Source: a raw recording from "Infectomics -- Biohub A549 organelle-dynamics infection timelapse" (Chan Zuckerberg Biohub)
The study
Live A549 human lung adenocarcinoma cells carrying fluorescent reporters are imaged over time, uninfected or infected with virus, on a combined label-free and light-sheet microscope (Mantis). For this marker there are 4 uninfected fields (well A2) and 16 Zika fields (MOI 5, well B2).

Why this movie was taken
It is an uninfected control, with no virus or vehicle added; nobody chose it for what it shows. Left: fluorescence, green = SEC61B (endoplasmic reticulum; inferred from the plate name and signal pattern, as the archive labels every well G3BP1), magenta = pAL17, a viral infection reporter. From general knowledge, not the record, such flavivirus sensors are anchored in the endoplasmic reticulum and move to the nucleus once cut by the viral protease. Right: label-free phase, same field, one plane. 67 frames, 30 min apart, 3 to 36 h after the plate's other wells were infected; 0.227 µm per pixel. Frame 5 is empty (black). Fluorescence is a projection that may not span the cells' depth, with gamma 0.7 and fixed contrast; bright parts can saturate. Bleaching, drift and focus are uncorrected. Fields of a well may overlap.

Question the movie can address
Without virus, what do the cells, the green signal and the reporter's level and location do over time, as a baseline for the Zika fields?

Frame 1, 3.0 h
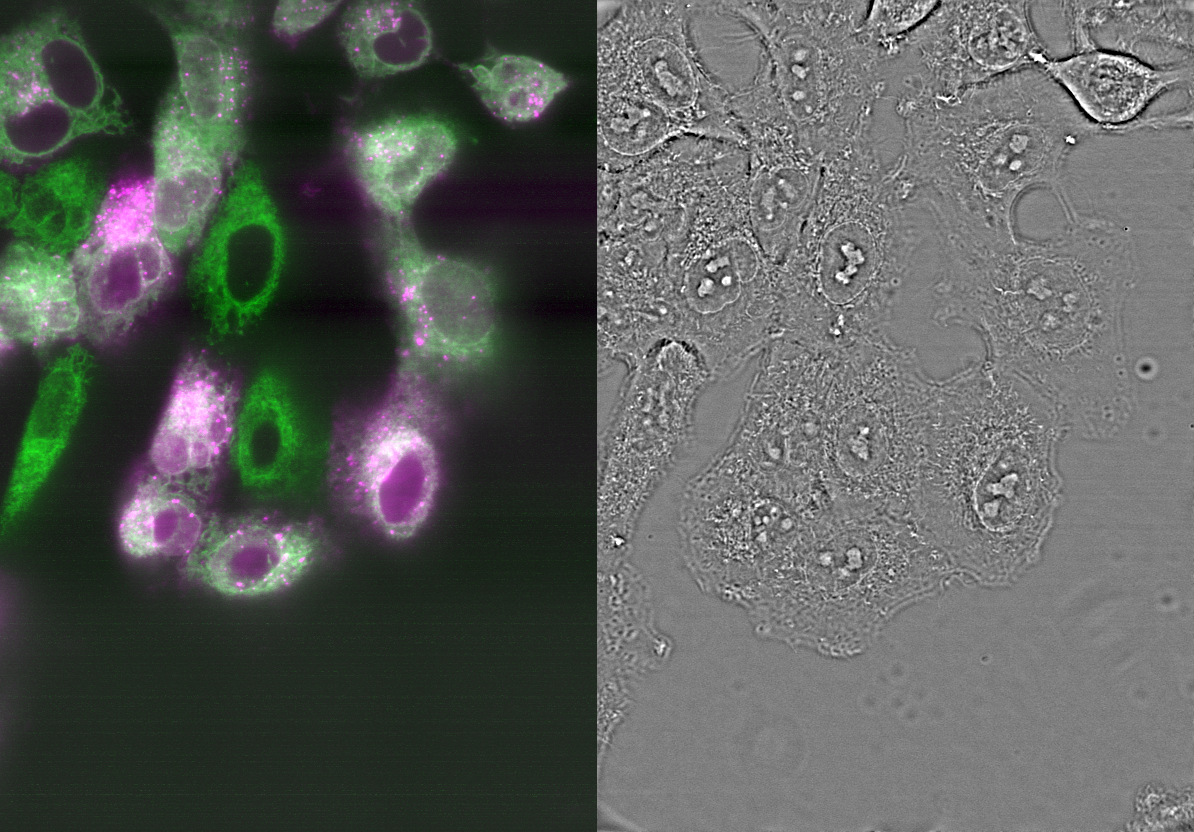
These A549 cells, a lung adenocarcinoma line of epithelial origin, form a loose, living sheet. SEC61B, a subunit of the protein-translocating channel, marks their endoplasmic reticulum, where secretory and membrane proteins are made. Zika would remodel this membrane network into replication sites. Reporters like pAL17 are generally tethered to the ER and released to the nucleus when the viral protease cuts them. With no virus here, the movie probes how the ER and reporter behave on their own.

The cells look healthy and well attached: phase shows intact nuclei with prominent nucleoli, and the cells bordering open substrate spread thin lamellae well beyond their ER-rich centres. SEC61B outlines nuclear envelopes, dense perinuclear ER and, at some margins, separate tubules, with no obvious collapse of the network. Several nuclei appear lobed or multiple within one cell.

Reporter level varies greatly between cells. Some show almost only SEC61B, while others carry pAL17 across the ER and in cytoplasmic puncta, possibly lysosomes or aggregates. Importantly, several uninfected cells already hold reporter in the nucleus, most clearly one at the island's edge. Leaky cleavage or untethered reporter from high expression could explain this, so nuclear signal alone cannot prove infection; change over time within a cell will be more informative.

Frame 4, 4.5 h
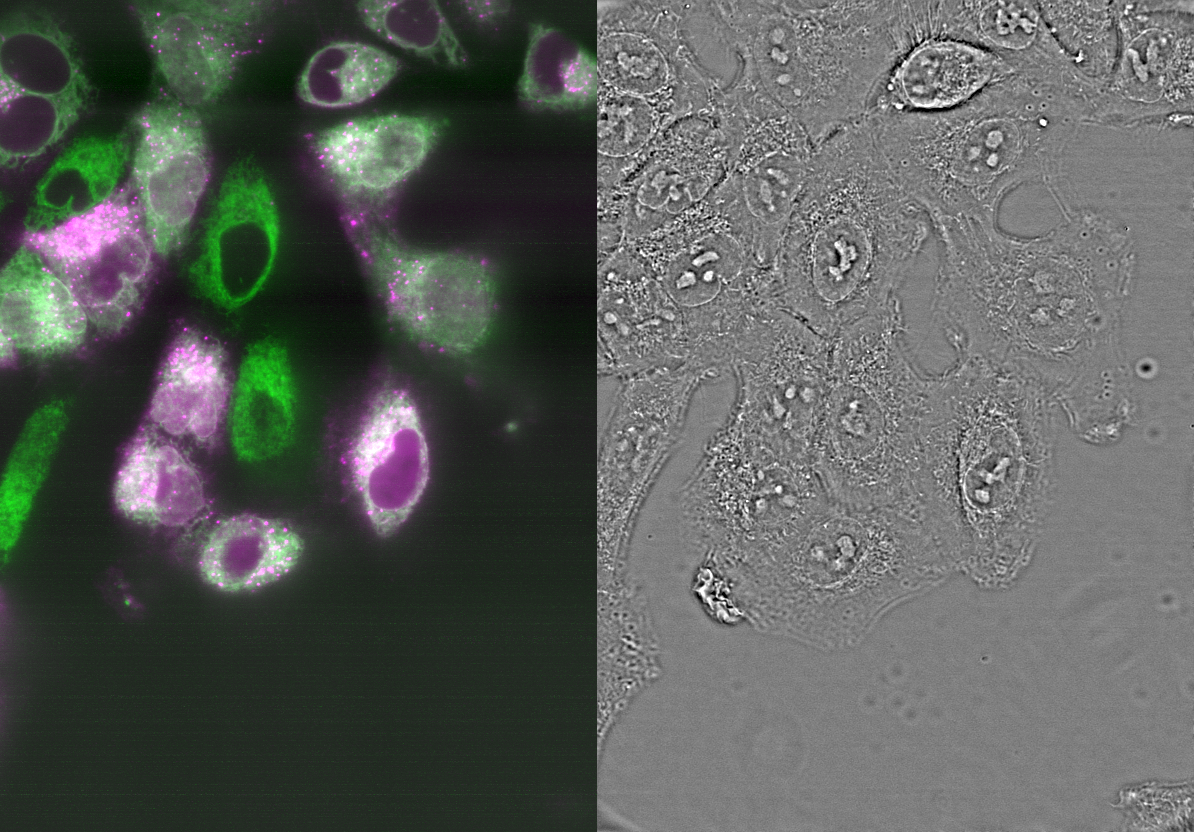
The sheet is crawling and reshaping while each cell keeps its own reporter pattern. pAL17 still fills the nucleus of the bright island-edge cell, even as that nucleus bends into a kidney shape, and SEC61B-dominant neighbours keep dark nuclei. No cell clearly shifts its reporter from ER to nucleus, so the nuclear signal looks like a standing feature of these cells rather than new cleavage, although 1.5 h is short.

The free margins are active. The edge cell narrows as its lamella draws in, and by 4.5 h two protrusions have crumpled into thick folds, one abruptly within half an hour. Both carry faint fluorescence, the larger one pAL17 puncta, so they are probably retracting, folded lamellae, though a shed fragment or debris is possible.

At the top, one cell moves in, rounded at 4.0 h, then elongates with retraction fibres; its visible nucleus argues against mitosis. A spindle-shaped neighbour flattens. Moderately pAL17-filled nuclei come into view in both as they spread. The signal over these nuclei falls as overlying ER thins, while reporter remains in the nucleus, so the pool was probably hidden rather than newly made. The ER meanwhile follows cell shape without collapsing.

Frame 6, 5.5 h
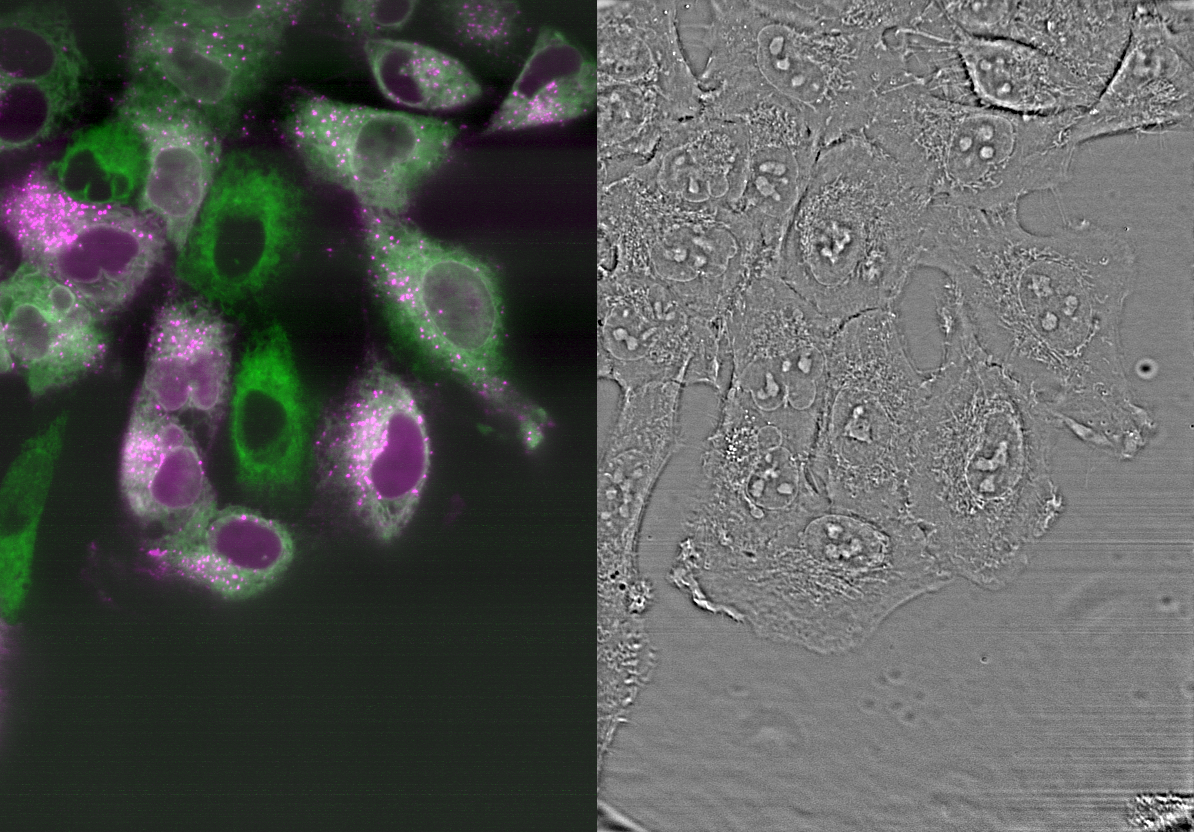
The margin keeps remodelling, and the ER now shows that the folded edges belong to living cells. In the right-hand edge cell, SEC61B runs from the perinuclear ER into a narrow tail tipped with pAL17 puncta, where a faint isolated spot lay before. This favours a retracting lamella over debris there. The larger fold at the bottom thins into a strip, so it is probably being re-spread or resorbed. Above the right-hand edge cell, a gap in the sheet is still closed off from open substrate only by thin, taut strands, probably retraction fibres left between the two cells, and the spindle cell at the top moves on.

Puncta and nuclei look sharper across many cells at once, which fits a focal shift better than new puncta or cleavage. SEC61B-dominant nuclei remain dark, while pAL17 fills other nuclei evenly. Small SEC61B-ringed bodies beside two nuclei, one containing pAL17, may be micronuclei or nuclear lobes. That would fit the genomic instability of this line and is a baseline oddity, not a viral effect.

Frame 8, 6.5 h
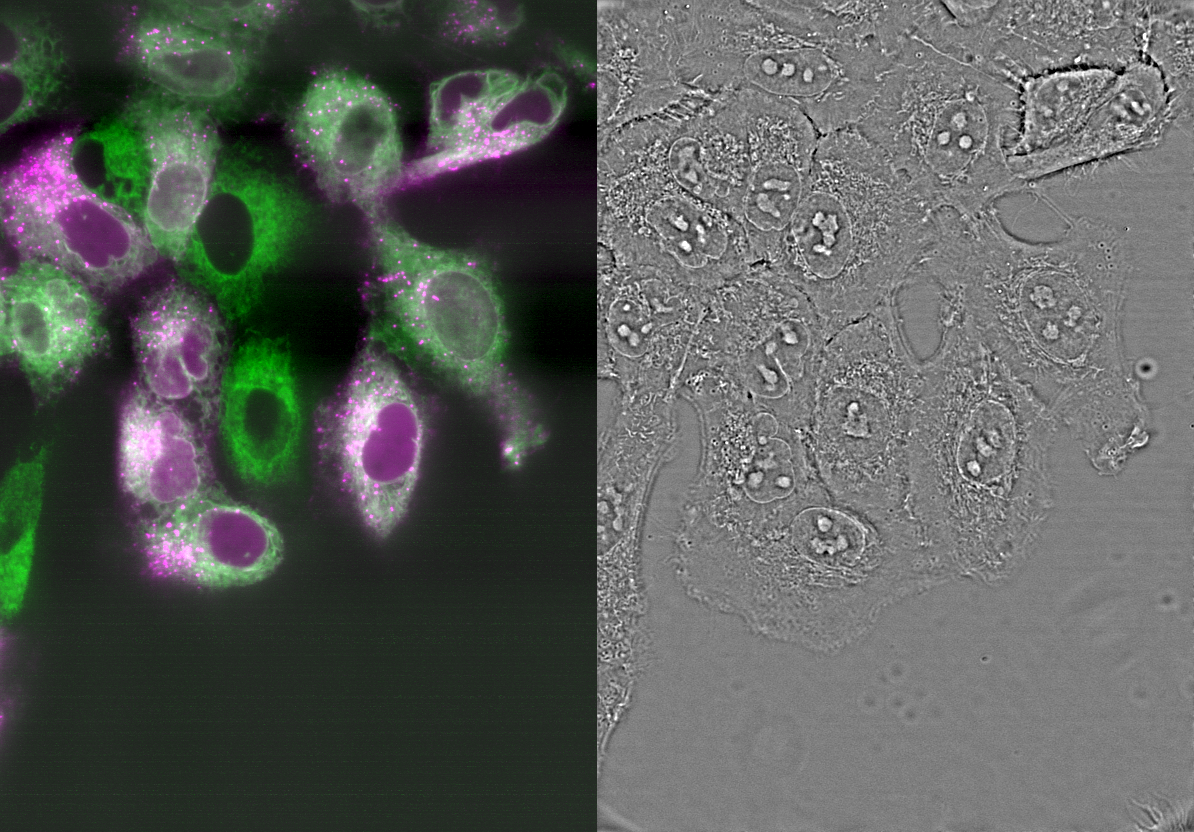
The sheet is still rearranging by crawling and contact, and the folded margins are turning out to be reversible. The crumpled fold at the bottom is gone by 6.5 h, replaced by a smooth, broad lamella, so that cell most likely re-spread it rather than shedding it. The right-hand cell's tail also opens out by 6.0 h, then bunches up again at its tip, which suggests cycles of spreading and retraction.

At the top right, two pAL17-carrying cells come together. They touch at 6.0 h and by 6.5 h press into a compact pair, with thick, refractile edges and retraction fibres. A boundary still runs between them in phase, so this looks like close packing rather than fusion. A process from the pair reaches the neighbouring cells.

Both cells of the pair carry pAL17 in ER and puncta and, more weakly, in the nucleus, at somewhat under half the level of their own cytoplasm. Their nuclei had this signal before the cells met, so contact did not cause it; a small soluble pool of a mostly ER-anchored reporter would explain it. The edge cell's nucleus becomes less bent but stays filled, so nuclear shape and reporter location vary independently here.

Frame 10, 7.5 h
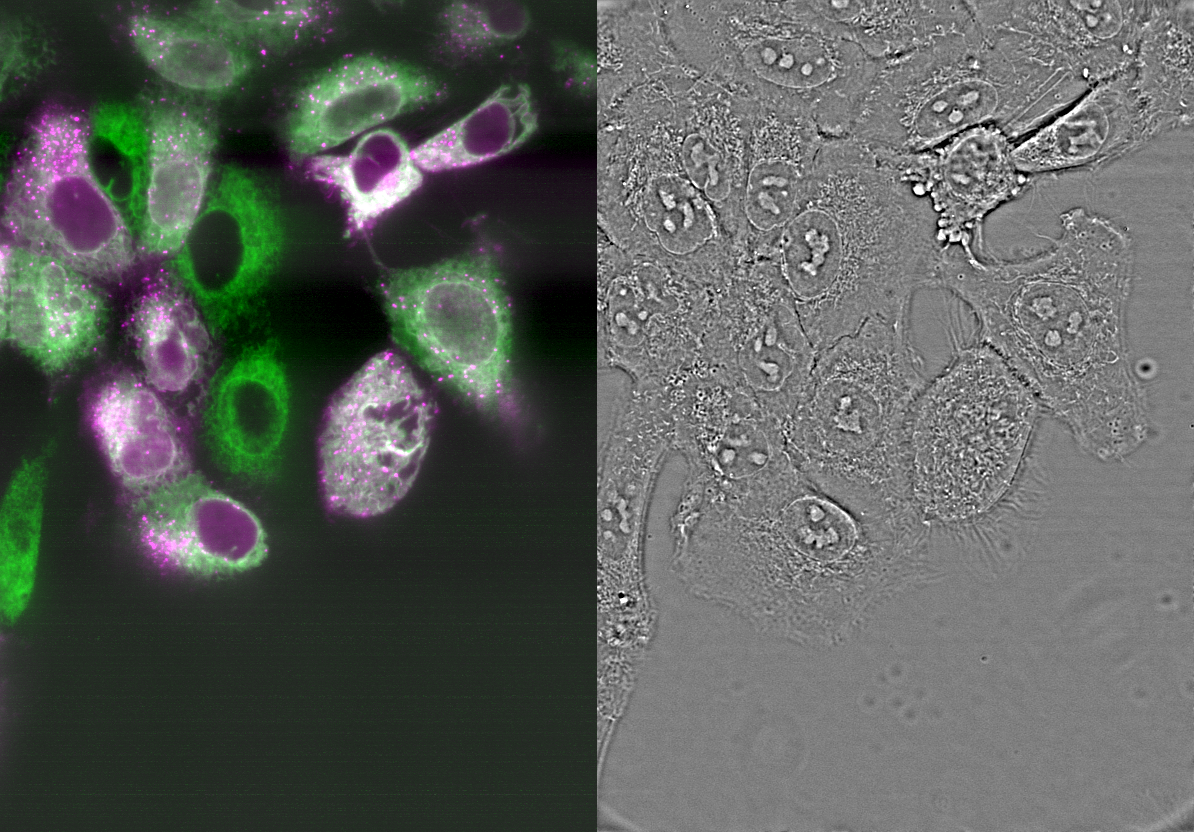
The bright island-edge cell has entered mitosis. At 7.0 h its nucleus has lost its bent outline and thin SEC61B-lined folds indent it, while its nucleoli fade in phase. By 7.5 h the cell has drawn in its lamella, leaving retraction fibres, and has no nuclear outline or nucleoli. The envelope has therefore broken down within half an hour, probably placing the cell in prometaphase. ER membrane now threads between dark patches, probably chromosome-rich regions that exclude it. The nuclear pAL17 pool has dispersed, presumably mixing into the cytoplasm, so division can relocate this reporter without virus.

The top-right pair draws apart until only a narrow contact remains, supporting close packing over fusion. The leading cell contracts into a bright, blebbing body, but its intact nucleus argues against late death. Its nuclear and cytoplasmic pAL17 brighten together, the nucleus staying at roughly a quarter to a third of the cytoplasm, so contraction probably thickens the cell rather than moving reporter into the nucleus. The right-hand cell's bunched tail re-spreads, and the strands that closed the gap above this cell are gone by 7.0 h.

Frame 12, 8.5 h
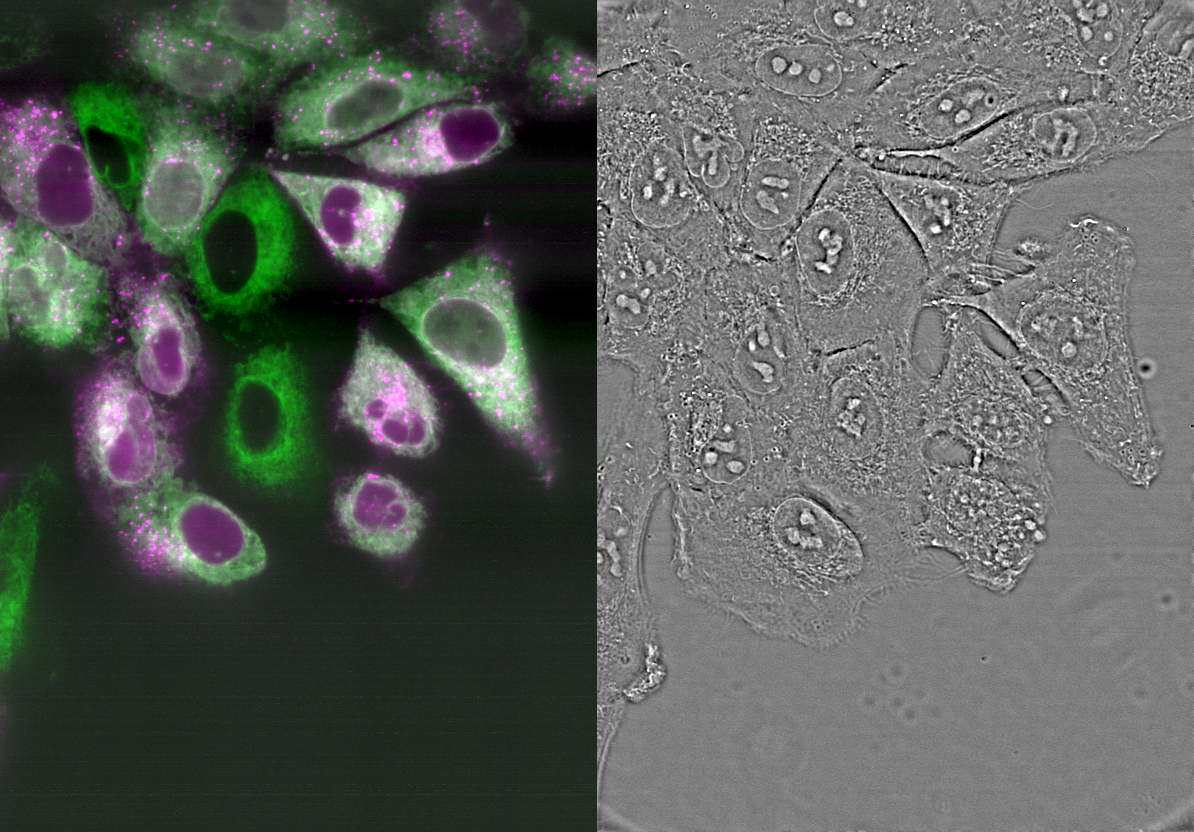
The edge cell completes division, confirming the mitosis, and its daughters quickly rebuild the nuclear reporter pool. At 8.0 h the cell is rounded, held by radial retraction fibres, with ER and pAL17 puncta around a dark centre that is probably chromosomes. By 8.5 h two daughters lie apart, and a short refractile link between them may be a midbody. Both are already re-spreading into the space opened by rounding.

SEC61B again encloses their nuclei, and pAL17 has refilled these within half an hour, in the lower daughter to about 0.7 of its cytoplasm, close to the mother's 0.6 at 6.5 h. Reimport of an already soluble reporter explains this more simply than new cleavage. The upper daughter has several separate nuclear lobes or micronuclei, so irregular envelope reassembly or chromosome missegregation can produce such bodies without virus.

The blebbing upper-right cell flattens into a smooth triangle, so its contraction was reversible. Its nucleus and its former partner's keep pAL17 at about a third of their cytoplasm, much as before, so neither contraction nor spreading shifted reporter between ER and nucleus. SEC61B-dominant nuclei stay dark.

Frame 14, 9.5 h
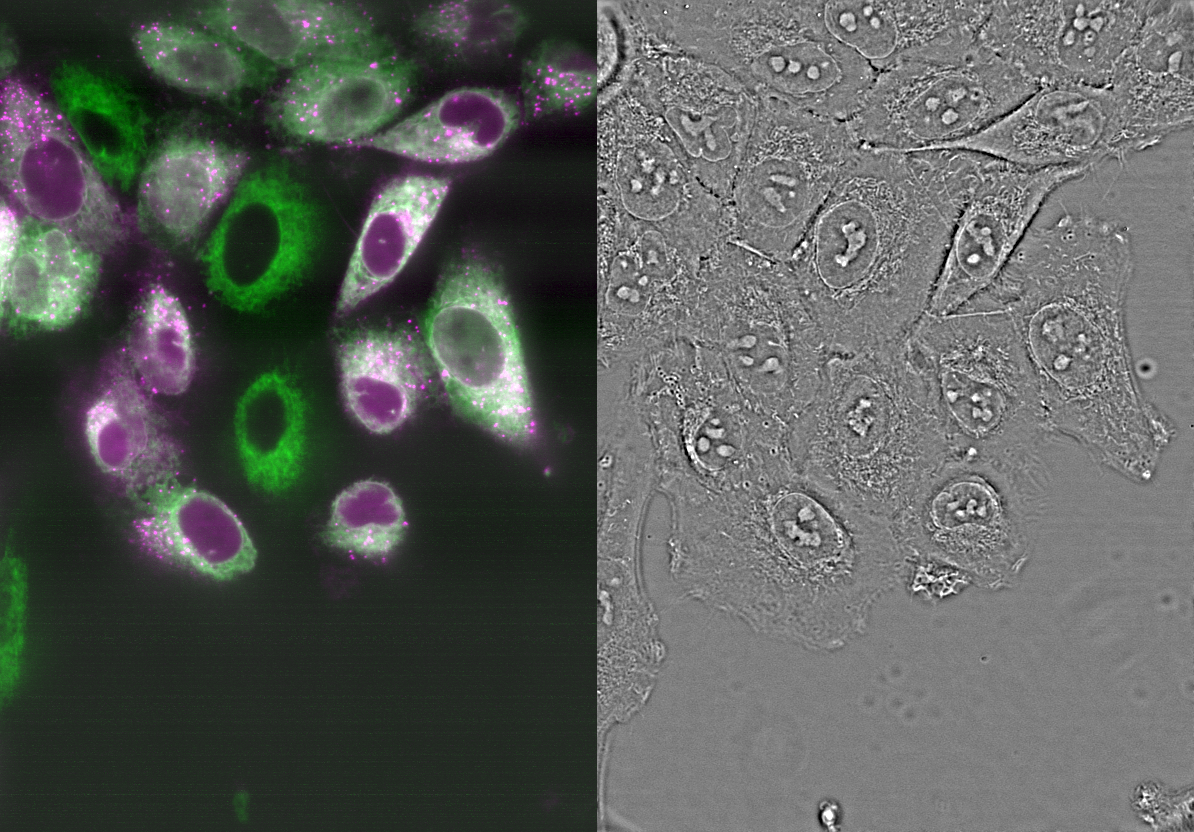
The two daughters are completing their return to interphase. In the upper one, the separate nuclear lobes of 8.5 h become, by 9.0 h, a single nucleus creased by SEC61B-lined folds, and by 9.5 h it is rounder with a short infolding left. The lobes were therefore probably connected parts of a nucleus still expanding through import and envelope growth, which weakens my suggestion of missegregation or micronuclei. Nucleoli become distinct in both daughters, suggesting that ribosome production is restarting, and pAL17 stays nuclear. A refractile dot between them is probably the midbody or its remnant.

The lower daughter blebs strongly at its free edge at 9.0 h, then flattens by 9.5 h, leaving a crumpled patch beside it. This looks like late cortical contraction during re-spreading rather than death.

The triangular cell becomes a spindle by 9.0 h, trailing thin pAL17-positive threads, probably retraction fibres. The right-hand cell draws in its pointed process. SEC61B-dominant nuclei remain dark.

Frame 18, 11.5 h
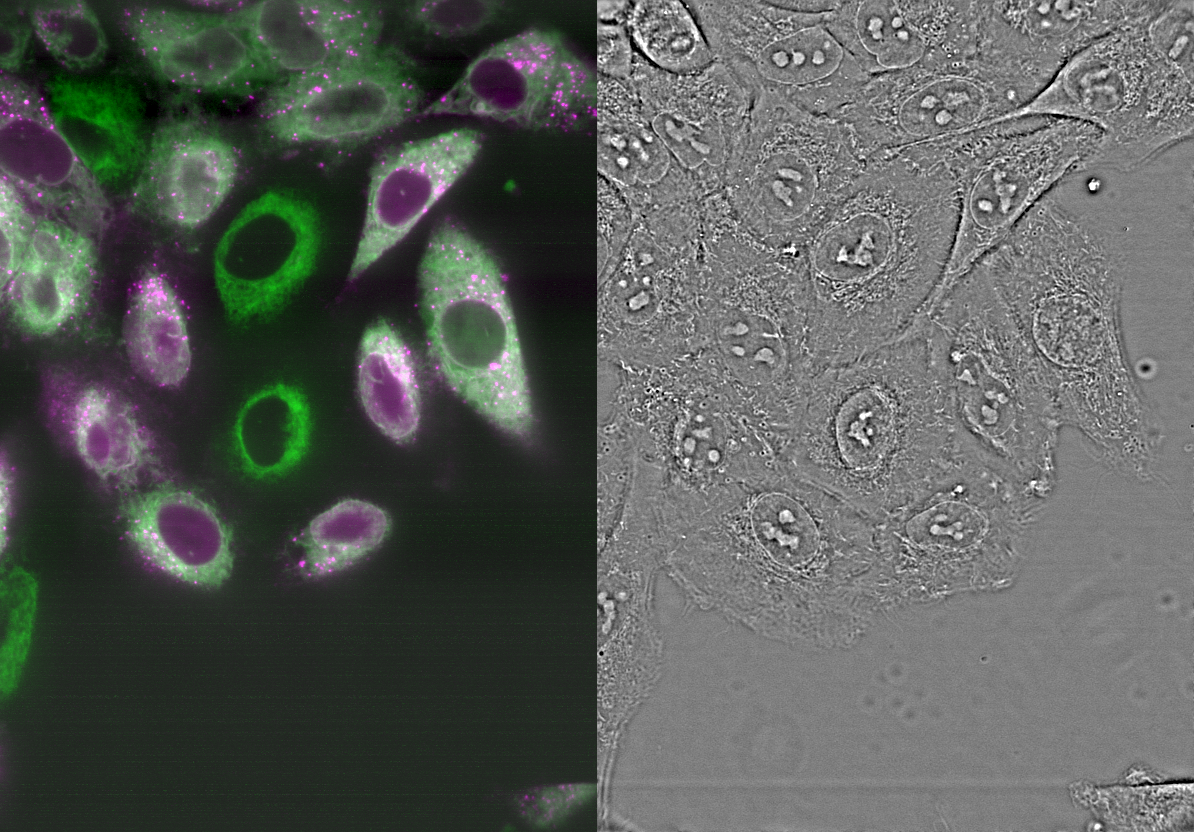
Both daughters have settled back into the sheet, and their nuclei are still reshaping. In the lower one, the SEC61B-lined infolding deepens at 10.0 h, is reduced to small creases by 10.5 h and is gone by 11.0 h, leaving a smooth oval; the upper one elongates but keeps folds. Both hold pAL17 in the nucleus, each only about 15% dimmer at 11.5 h than at 9.5 h while their cytoplasm dims alongside, so bleaching or flattening is likelier than loss from the nucleus.

The lower daughter's crumpled patch shrinks into a smooth lamella by 11.0 h. Its undivided neighbour crumples a margin at 10.5 h and re-spreads it by 11.5 h, so such folding is ordinary edge behaviour rather than a feature of division.

The right-hand cell may be preparing to divide: at 11.5 h its nucleoli fade into a granular nucleus and its upper lamella draws in, while SEC61B still outlines an intact envelope. Prophase is my guess; a focal shift could look similar.

SEC61B-dominant nuclei remain dark, so no new nuclear accumulation is evident.

